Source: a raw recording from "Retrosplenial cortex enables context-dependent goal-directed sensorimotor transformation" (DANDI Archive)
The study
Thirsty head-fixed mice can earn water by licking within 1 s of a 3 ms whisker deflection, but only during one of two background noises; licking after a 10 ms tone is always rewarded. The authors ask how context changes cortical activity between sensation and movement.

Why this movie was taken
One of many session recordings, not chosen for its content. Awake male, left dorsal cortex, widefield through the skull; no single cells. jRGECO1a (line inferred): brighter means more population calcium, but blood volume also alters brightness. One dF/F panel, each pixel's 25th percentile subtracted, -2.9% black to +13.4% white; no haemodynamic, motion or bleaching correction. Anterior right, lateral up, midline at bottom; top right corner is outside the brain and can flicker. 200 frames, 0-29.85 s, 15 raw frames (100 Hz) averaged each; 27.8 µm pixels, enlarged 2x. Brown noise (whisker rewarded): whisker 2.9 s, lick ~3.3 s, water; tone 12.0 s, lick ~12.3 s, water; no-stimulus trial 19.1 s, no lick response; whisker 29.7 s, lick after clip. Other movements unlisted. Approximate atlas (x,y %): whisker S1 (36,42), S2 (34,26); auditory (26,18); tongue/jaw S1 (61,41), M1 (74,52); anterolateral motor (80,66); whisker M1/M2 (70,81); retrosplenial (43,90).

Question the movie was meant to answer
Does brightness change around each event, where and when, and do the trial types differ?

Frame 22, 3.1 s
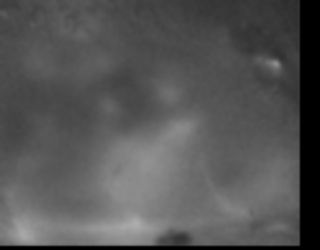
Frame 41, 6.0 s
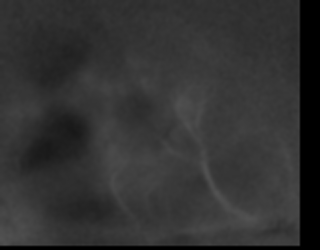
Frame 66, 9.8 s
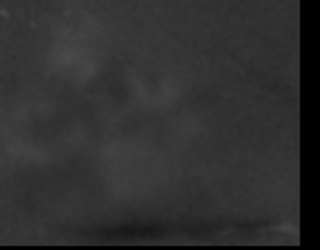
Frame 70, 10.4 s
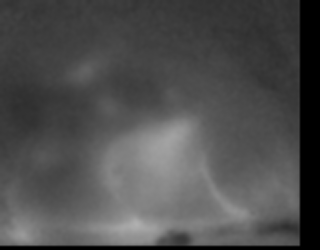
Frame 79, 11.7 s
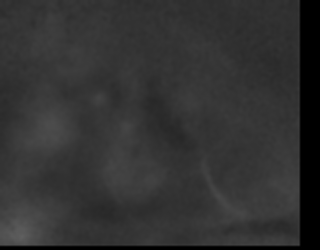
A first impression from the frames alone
The same pinpoint whisker S1 site lights repeatedly, with or without a deflection, often as an island in a dimmer disc. Seen: a very small focus returns to almost the same place at about 3.1-3.3, 7.7, 10.4, 18.8, 20.9 and 25.6 s, with a nearby streak at 29.9 s. Around it at 3.3, 10.4 and 20.9 s lies tissue that stays dimmer than the rest of the cortex. Only 3.1-3.3 and 29.9 s follow a listed deflection. Whisking across the whole pad should light the barrel field more broadly. Inference: one barrel column may be the only one strongly driven, for example because one whisker is kept long, weighted or touches something, while neighbouring columns are deprived or laterally suppressed. This could also explain the unexplained dark patch beside whisker S1 as undriven barrel field. If so, self-motion reaches the same column as the rewarded stimulus, and the animal must tell the two apart.

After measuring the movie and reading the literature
A barrel-sized spot flashes without whisker stimulation
In mice with every whisker cut except one, a quarter-millimetre spot in the whisker area of the brain keeps lighting up without any stimulus, and in two of the four calcium-imaged mice it clearly coincides with the place that lights when the remaining whisker is moved.

Each large whisker has its own column of mouse somatosensory cortex, about 0.3 mm wide. Here a spot of that size lights again and again at one place, mostly with no whisker deflection. The first reader guessed that one whisker had been kept and others cut.

What limits the claim comes first. In this mouse, PB173, the deflection test is weak: 2 of 5 deflections over two sessions peak at the spot, and none raises it beyond what random moments reach. Whisker movement could not be seen. The spot is also not unique, since two other places recur, and a clear island in a dimmer disc is present in 11 of its 35 stimulus-free frames, not most.

The spot itself is real. It is 0.26 mm wide at half height and its centre wanders by about one pixel, 28 µm. Outside stimulus windows it returns in 34 of 185 frames, where a typical nearby place scores one. It returns in 3 of 4 calcium mice, at the same pixel in both PB173 sessions, and never in the tdTomato mouse, whose movie had the same averaging and smoothing. PB185 does not show it.

The guess about whiskers is right: the Methods say that all but C2 were trimmed, and that C2 carried a metal particle and was the one deflected. Defining the spot from stimulus-free frames only, 6 of 11 deflections peak within 70 µm of it, against 1.2 expected by chance. PB177 and PB187 give 4 of 4. I therefore take it to be the C2 column, with about 90% confidence in those two mice and 75% in this one, where the support is the single intact whisker, two matching deflections and shared fluctuation with a spot near whisker S2.

The cause is untested. Movement of the loaded whisker is likeliest, because C2-column neurons depolarise when C2-only mice start whisking (PMC10263341). Internally generated activity is the main rival, as C2-like motifs occur spontaneously (PMC7026117) and a third of focus frames are globally quiet.

The dim surround outlasts the spot, which suits unengaged, trimmed barrels better than suppression by C2; blood volume is not excluded. The black patch behind it is another territory below baseline, so that extension fails.

In the passages read, the paper gives the preparation and evoked responses but not this unprompted spot. What remains new is a mesoscale view of known biology, of modest interest.

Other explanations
1. Internally generated column activity without whisker movement: about 0.25. For: foci in globally quiet frames such as 18.75 s; published C2-template motifs. Not separable without whisker video.
2. In PB173 the spot is a neighbouring barrel or another recurrent whisker-field site rather than C2: about 0.2. For: 0 of 3 deflections in its other session match, and (53,62) recurs nearly as often. Against: 2 of 2 in this movie match, C2 is the only intact whisker, S2 co-fluctuation.
3. Motion, fixed vessel pattern or uneven optical gain: about 0.03. Against: tdTomato through the same processing shows no peaks.
4. Dim disc: (a) trimmed barrels not engaged while mouth and trunk areas light, about 0.55; (b) suppression by C2, about 0.15 (the disc persists as the focus fades, frames 24-26, a check, which argues against); (c) blood volume or optics, about 0.3, untestable here. The ring is also dim in 30 of 30 brightest frames in PB177 and PB187, but 26 of 30 in PB173's other session and 10 of 30 around PB185's hotspot.
5. Reader's extension that the black patch is undriven barrel field: not supported. It centres near (18-31,60-72) px, spans up to 3.6 mm2, is posterior/medial of whisker S1 and falls below baseline.

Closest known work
Nearest: PMC10263341 (opened): awake head-fixed mice, all whiskers but C2 trimmed; C2-column excitatory, PV and VIP neurons depolarise at onset of free whisking. Same preparation and column; differs in being single-cell, with no map or surround.
PMC7026117 (opened): VSD imaging; spontaneous motifs matched to each animal's C2-evoked template. Same idea of unstimulated C2-like activity; differs in dye, purpose and no C2-only task.
PMC10860602 (opened): C2-only mice; whisking raises firing in 21% and lowers it in 49% of regular-spiking wS1 units, through thalamus and S2. No imaging; mixed sign bears on the whisking explanation.
PMC8788860 (opened): same lab, C2 task; wS2-projecting neurons rise before spontaneous licking and are correlated at rest. Cellular.
PMC5174115 (opened): review of spontaneous activity; cites Ferezou 2006 (lead, not opened).
PMC9605983 (abstract only): sparing one vibrissa reorganises the map.
Left as new: only the mesoscale picture of one recurring column-sized spot in a dimmer field, in 3 of 4 calcium mice.

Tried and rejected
Claim that unprompted events are as large as evoked ones: withdrawn. In this movie stimulus-free DoG reaches 0.81 against 0.87 after deflection, but 150 ms averaging dilutes a brief response to a 3 ms deflection, maxima come from unequal numbers of frames, and in PB177 evoked exceeds stimulus-free (1.11 against 0.86).
Processing as cause: 15-frame averaging and 0.8 px smoothing apply equally to the tdTomato movie, which shows no focus; per-pixel percentile subtraction makes disc and focus brightness relative, not absolute; the 30 s excerpt limits all counts. Haemodynamics not corrected.
Static optical gain: r 0.45 with local brightness, about 20% of variance. Flicker/motion: r 0.28 with corner. Simple lick signal: the focus is also in quiet frames, and PB177 shows none around its 13.5 s tone lick.
Uniqueness of the site: rejected. Whole-map similarity of spontaneous and evoked patterns outside the focus: r 0.31, 0.62, 0.19, 0.03, not claimed. S2 co-fluctuation: best partner is near S2 only in PB173; in PB177 and PB187 it is (81,66) and (80,77), outside S2. PB185 at (64,53) was a wrong centre; repeated at its evoked site (51,54), still weak.
No mesoscale report of a recurring spared-whisker column found in ten searches of the open set (titles and abstracts).

